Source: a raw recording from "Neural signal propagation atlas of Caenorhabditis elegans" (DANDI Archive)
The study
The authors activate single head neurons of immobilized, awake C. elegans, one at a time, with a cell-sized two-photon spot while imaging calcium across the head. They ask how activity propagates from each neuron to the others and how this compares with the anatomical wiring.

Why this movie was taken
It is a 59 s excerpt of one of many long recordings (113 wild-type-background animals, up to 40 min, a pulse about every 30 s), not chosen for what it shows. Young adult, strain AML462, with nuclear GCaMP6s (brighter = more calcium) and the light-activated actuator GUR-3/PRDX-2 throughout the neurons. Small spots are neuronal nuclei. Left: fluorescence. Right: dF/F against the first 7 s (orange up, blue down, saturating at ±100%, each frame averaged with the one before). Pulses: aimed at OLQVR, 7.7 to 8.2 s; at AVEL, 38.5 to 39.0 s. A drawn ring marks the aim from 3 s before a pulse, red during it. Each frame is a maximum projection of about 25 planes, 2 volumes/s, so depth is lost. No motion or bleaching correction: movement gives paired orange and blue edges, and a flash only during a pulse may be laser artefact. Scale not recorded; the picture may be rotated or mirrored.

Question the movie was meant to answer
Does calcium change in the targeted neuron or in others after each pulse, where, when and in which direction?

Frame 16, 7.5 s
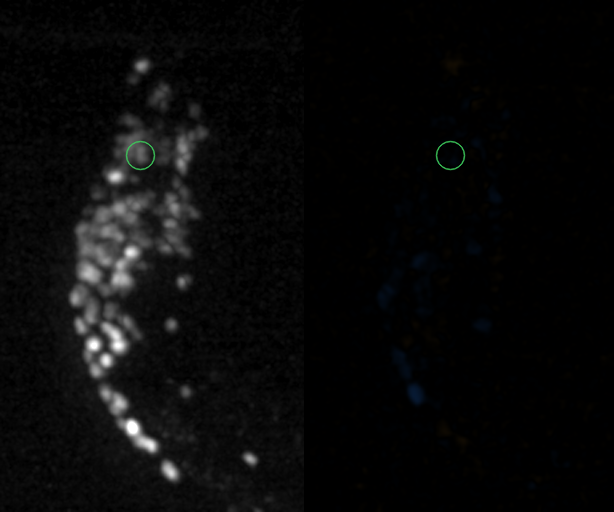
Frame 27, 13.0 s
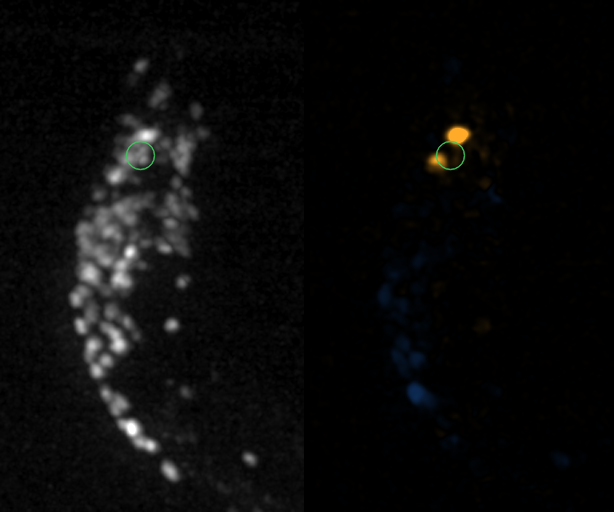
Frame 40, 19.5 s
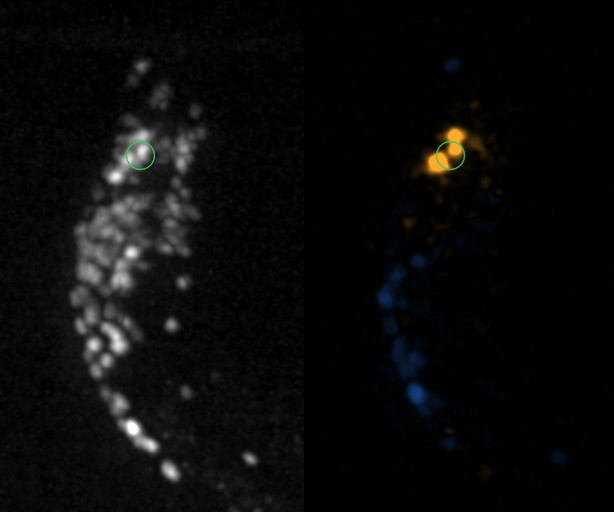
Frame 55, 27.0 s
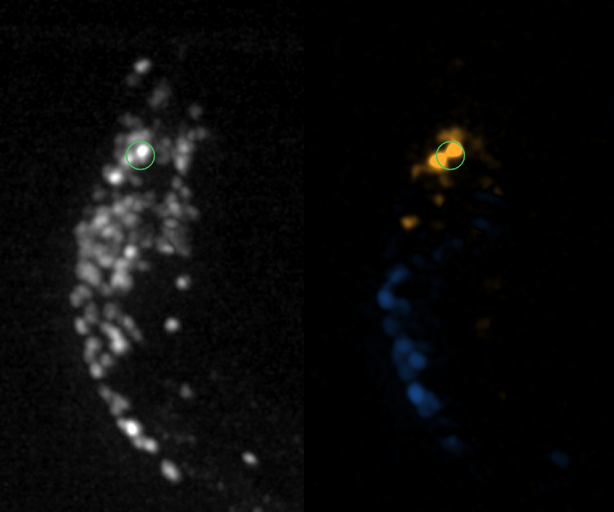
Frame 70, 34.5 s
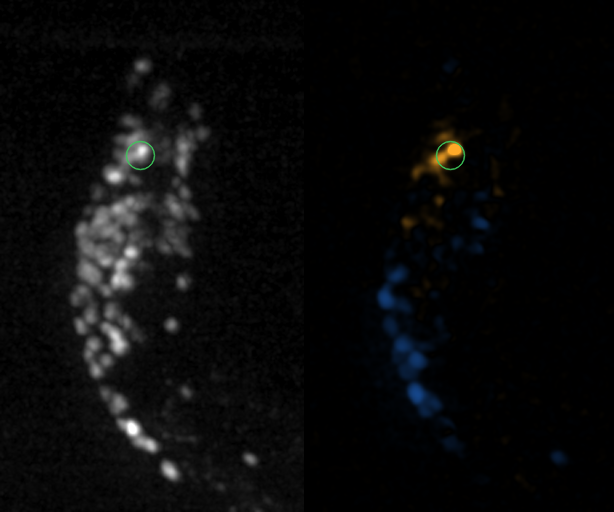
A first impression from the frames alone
Three neighbouring neurons rise in turn after the OLQVR pulse, and the one inside the ring is last and lasts longest. Frames show the noseward cell rising about 1 s after the light, the flank cell 1 to 2 s later, and the cell inside the ring only by about 15 s. That last cell stays near four times baseline until about 40 s, while the first two decay in order. Direct GUR-3/PRDX-2 drive should favour the illuminated cell, so a 7 s lag there is unexpected. Inference: the sequence may be a local relay in which a transient cell hands excitation to a self-sustaining or peptide-driven one. Alternatively, OLQVR may be the first responder, with its nucleus offset from the aim.

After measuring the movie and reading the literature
Neighbours light up before the laser-targeted worm neuron
After one half-second laser pulse aimed at a nerve cell in a worm's head, a nearby spot of cell activity began to brighten within about two seconds, a second spot about two seconds later, and a cell inside the aim ring only after about six seconds, though it stayed bright for roughly half a minute; whether that last cell was the one hit could not be settled.

A pulse aimed at the labial mechanoreceptor OLQVR was followed by an ordered rise of calcium in a small anterior group, in one trial of one animal. A noseward spot began 1.7 s after the pulse started and reached 5.6 times baseline; a flank spot began at +3.7 s and reached 5 times; a nucleus inside the ring reached half height only at about +10 s, held four times baseline until 40 s and half-decayed at 48.5 s. The order holds at every threshold and in 2000 of 2000 noise-added resamples. The head was still to 0.15 px and the spots are bright together.

The claim needs a repeat OLQVR pulse, a sham, and depth. None could be run. No other clip has OLQVR. The broader pattern, a neighbour starting before the in-ring cell, appeared at this animal's AVEL pulse but in 0 of 5 clearly responding pulses in other animals.

Evidence that the early spots are evoked is moderate. They are the only fast, at-least-twofold rises within 10 s: 2 of 6 peaks near the aim, 0 of 53 elsewhere, with none outside the post-pulse windows. That detector misses slow risers, so the late nucleus has no such null.

Which cell was hit? The flash sits at (140,153), 4-5 px from the late nucleus and about 18 px from the first responder, which shows no flash excess. Light landed laterally where drawn, but target and late nucleus cannot be separated. The maximum projection could therefore have merged two nuclei at different depths in the ring, hidden an axial miss, and made one flank or noseward spot of several cells. It could not create the order of three separate positions. Volumes taken every half second limit timing to about 0.5 s; the one-minute excerpt leaves only 7.7 s of prior record.

The late nucleus's lag is less secure than its rank. Corrected for neighbour light it starts at +6 to +8 s, later than six clear aimed responses elsewhere (+1.2 to +4.7 s), but by the same uncorrected measure it is +4.2 s, within that range.

I favour an evoked local response (0.45) over direct drive of the noseward cell (0.3) and spontaneous activity (0.15). Mechanism, including the first reader's relay, is untested. The nearest opened paper is the source, which says most close neighbours stay silent and responses vary. OLQ's gap-junction partner RIH can stay active for up to 25 s after touch: a lead only, since no responder is identified. What is new is a single-trial order. Traces in 3D over every OLQVR pulse would decide.

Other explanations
(1) A is the directly driven cell, by depth or aim error, light on its process, or wrong identity, with C downstream: about 0.3. For: A's +1.7 s lies in the usual range of aimed cells. Against: flash at (140,153), none at A about 18 px away; the paper's axial test found no activation 4 um off. Under this rival a long C plateau has a lead: RIH, gap-junction-linked to OLQ, showed touch-evoked transients of up to 25 s, but C is not identified.
(2) Spontaneous co-activation: about 0.15 for the whole group; higher for C alone. For: one trial; slow spontaneous-looking changes exist in these clips, and 2 fast rises fell outside the 10 s windows in the other five movies, one of them at the very edge of a pulse. Against: the clustering and latency of A and B.
(3) Peroxide diffusing from the spot: about 0.03; order is inverse to distance.
(4) Motion, focus, display or one nucleus seen thrice: about 0.02.
Remainder: mixtures, such as evoked A and B with unrelated C.

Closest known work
Nearest: PMC10632145 (opened, passages). Same preparation and data; reports trial-variable downstream responses and mostly silent neighbours. Left as new: only the single-trial order, with neighbours leading the ring cell.
PMC11228852, TWISP (opened, passages): same strain; AIYL stimulation gives large responses in AIYL, AIMR and AIML without known monosynaptic connections. Same: several cells respond to one aim. Differs: no target-last order in the passages read.
PMC3145979 (opened, passages): OLQ, CEP and FLP linked by gap junctions through RIH; RIH touch transients up to 25 s and needing unc-7. Same: OLQ drives other cells with a long-lasting response. Differs: touch, not optogenetics; cells here are unidentified.
PMC3675673: abstract only. PMC11651592: searched for OLQ, no match.

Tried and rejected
Motion or one nucleus changing depth (rejected). Bleed from A and B as the whole of C (explains only C's early apparent onset). A common lateral aim offset in this animal (leading cells lie in different directions at the two pulses, and the flash is at the aim). Separating the aimed nucleus from C failed: under one nuclear width apart, and the 'aim' component copies C at lower amplitude. Order as noise: rejected within this trial. Fast-riser detector: finds A and B, misses C and AVEL, so gives no null for slow cells. First NMF run failed, redone. Searches for a target-last sequence found none.

